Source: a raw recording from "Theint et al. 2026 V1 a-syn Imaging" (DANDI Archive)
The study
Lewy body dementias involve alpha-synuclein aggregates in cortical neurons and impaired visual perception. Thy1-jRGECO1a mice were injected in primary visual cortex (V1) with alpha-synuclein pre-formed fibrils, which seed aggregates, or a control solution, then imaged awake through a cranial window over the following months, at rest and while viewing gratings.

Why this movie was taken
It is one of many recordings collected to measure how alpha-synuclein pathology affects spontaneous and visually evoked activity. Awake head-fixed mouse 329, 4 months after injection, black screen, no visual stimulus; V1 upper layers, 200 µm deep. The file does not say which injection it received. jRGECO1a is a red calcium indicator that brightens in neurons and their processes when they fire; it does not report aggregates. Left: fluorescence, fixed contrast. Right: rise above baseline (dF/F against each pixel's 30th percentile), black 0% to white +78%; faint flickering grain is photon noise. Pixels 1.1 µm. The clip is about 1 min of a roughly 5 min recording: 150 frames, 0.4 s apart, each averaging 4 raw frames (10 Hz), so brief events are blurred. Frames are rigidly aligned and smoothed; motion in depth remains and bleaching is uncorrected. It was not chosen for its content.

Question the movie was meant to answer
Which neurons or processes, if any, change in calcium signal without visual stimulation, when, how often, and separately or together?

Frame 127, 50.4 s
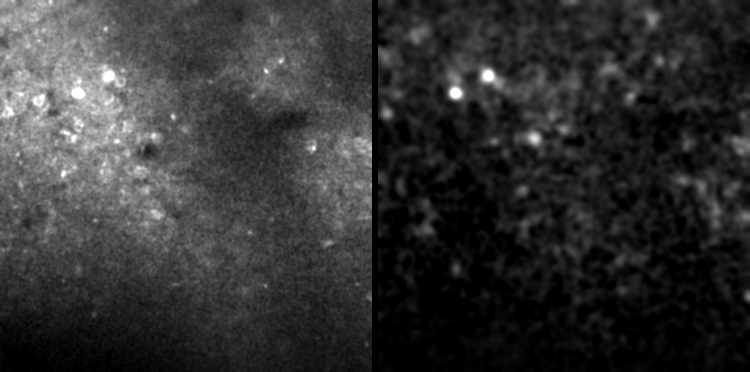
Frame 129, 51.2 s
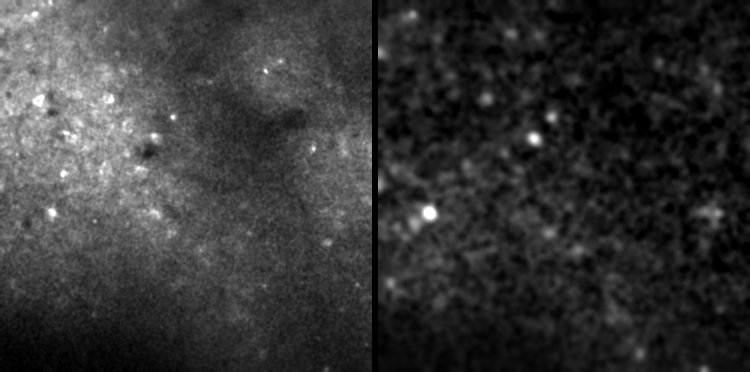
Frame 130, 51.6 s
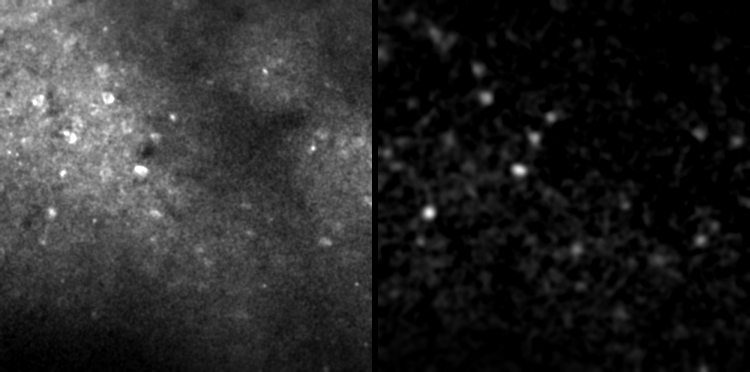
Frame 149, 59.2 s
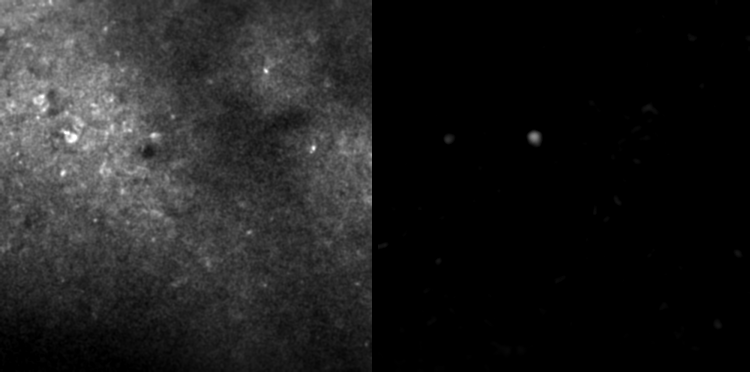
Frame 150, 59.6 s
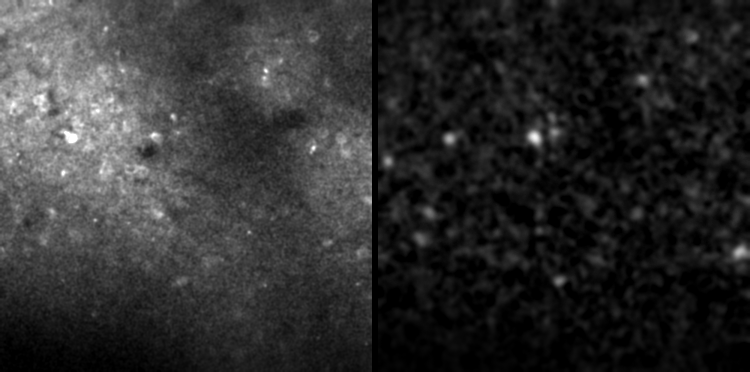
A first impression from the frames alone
One neuron stays active for nearly seven seconds, with two distant cells active over much of the same time. Most bursts here clear within about a second. This soma stays high from 52.8 s to the end, with a partial dip at 56.0-56.4 s, while neuropil is often low. The indicator decays in 110-180 ms in such mice, so renewed spiking is needed unless this cell handles calcium abnormally. The dip and recovery, and the similar dip in the companions, favour renewed spiking from a shared selective input that barely shows in the mesh. Possible drives are an arousal or locomotion episode, a persistent-activity subnetwork, or hyperexcitability. The injection is unknown, so pathology cannot be assigned.

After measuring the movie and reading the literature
Three cortical cells stay active together for seconds
In the visual cortex of an awake mouse facing a black screen, one nerve cell stayed bright with calcium for at least seven seconds while two cells 160 and 260 micrometres away switched on with it, once only, most likely a rare but ordinary shared bout of firing.

What speaks against a strong reading comes first. This is one episode in one minute. The three cells are uncorrelated in the rest of the clip (r 0.04-0.16), and their other events were not shared. A slow focus change runs through the period and reverses at 59.2 s, where all three cells dip. Running, pupil, injection and the 10 Hz data are not available.

What is seen: one cell beside a dark, vessel-like profile flashes at 50.4-51.6 s, falls nearly to baseline, then turns on at 52.4-52.8 s and stays above threshold to the end of the clip, at least 7.6 s. Two cells 162 and 258 µm away rise within about one frame. Of 602 automatically detected runs, 529 last one or two frames and 2 exceed 4 s, both in this episode. The observation is confirmed. The co-activity survives a search-corrected shift test (p=0.016, the floor), though it rests on a single joint event.

Focus alone is unlikely. At frames 131-132 the puncta were already close to their late pattern while the second and third cells were dark, and the focus score ramps whereas the cells step. The brightening has the shape of the cell's earlier transients. Focus may still have enlarged the signals and made the last dip. The 56.0 s dip is not explained by it.

Renewed firing is the best inference, about 70%. The signal fell from 0.47 to 0.06 in one 0.4 s frame just before the episode, and the indicator's half-decay is 110-180 ms. Some later falls are slower (tau 0.8-1.6 s), as expected if firing tapers, but that is not shown. Shared input is weaker: the pooled dip match is p=0.012, 0.037 after removing field brightness, and no pair reaches significance. A stable persistent-activity subnetwork is not supported. Arousal or movement is plausible, since 28% of such cells respond to running in darkness, and untested. Pathology cannot be assigned.

Long events of 5.2 s or more occur in 2 of the 5 other movies, both with gratings, and in 0 of 489 ROIs of the three other spontaneous clips. Distant co-active triples exceed chance in all 6 movies, so co-activity itself is ordinary, as in published V1 ensembles. What is left as new is one example of unusual length. The source paper could not be opened; only its record was read. The decisive check is the remaining four minutes at 10 Hz: do these cells enter a long joint state again, and does it follow movement?

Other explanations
1. Arousal, whisking or running as the trigger (compatible with the best explanation): about 40%. For: abrupt joint onset, small focus change and slightly larger frame jitter (0.26 vs 0.11-0.22 px), 28% of L2/3 excitatory V1 cells run-responsive in darkness (PMC5030095). Against: no field-wide brightening (0.85-1.02 of median); behaviour is not in the file.
2. Focus change as the main cause: about 10%; as a contributor to size or to the last dip: likely. For: held-out focus score high in frames 133-144 and low at 148-149; block correlation lowest (0.962 vs 0.976-0.981). Against: at frames 131-132 the score was already 0.66 and 0.78 while A was 0.06 and 0.36 and B and C <=0.04; a ramp does not give a step; A's brightening has its earlier transients' shape (patch r 0.89); the score does not track A, B or C before frame 126 (r -0.21 to -0.03).
3. Intrinsic plateau or persistent firing in A alone: about 8%; leaves B and C unexplained. Known in rat prefrontal slices under muscarine (PMC11630621).
4. Slow calcium handling in A: about 4%. Against: its fast falls. For: some slower falls.
5. Synuclein-driven hyperexcitability: about 5%, not testable; injection unknown, source title says hypoactivity.
6. Neuropil bleed-through or chance overlap: about 3%; rings flat, search-corrected p=0.016.

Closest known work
Nearest: PMC8376248 (opened, passages): ensembles of co-active L2/3 pyramidal cells in spontaneous activity of awake mouse visual cortex. Same: sparse scattered co-activity without a changing stimulus. Differs: GCaMP6, many frames per ensemble; no seven-second single-cell events in the passages read. Left as new: only one example of unusual length with a fast red indicator.
PMC5030095 (opened): 28% of L2/3 excitatory V1 cells run-responsive in darkness. Differs: running measured.
PMC8643497 (opened): fibril-seeded mice, S1 L2/3: more spontaneous activity, unchanged transient kinetics, higher correlation during whisking. Differs: striatal seeding, S1, 9 months.
PMC6181368 (opened): Thy1-jRGECO1a half-decay 110-180 ms; kinetics only.
PMC7459331 (opened): about 5% of auditory L2/3 cells fire prolonged bursts, to trained sounds.
PMC11630621 (opened): seconds-long persistent firing in rat prefrontal slices; in vitro.

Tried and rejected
- Projection or averaging as the source: the right panel is a per-pixel dF/F, but the events are in the left fluorescence panel too, so baseline division or right-panel display scaling did not make them. Averaging 4 raw frames can merge separate bursts into a smooth elevation and cannot invent 7 s; with 0.4 s bins a train of short bursts and continuous firing look alike. The excerpt cuts the end, so duration is a lower bound. The episode was chosen because it stood out.
- A focus projection built from the last block was circular; the leave-one-block-out deviation (0.104 vs 0.105 in the preceding block) made focus look unchanged, but the held-out score shows a real gradual change. My first report understated this.
- Vessel dilation: small vessel about 10% larger at most, mostly within earlier scatter.
- Field-wide onset: 12 ROIs step up at frame 133, against 33-37 at frames 82-83.
- My first report gave global brightness as 0.92-0.98; it is 0.85-1.02.
- Matching cells to the 3-month movie was not tested; identity is not claimed.

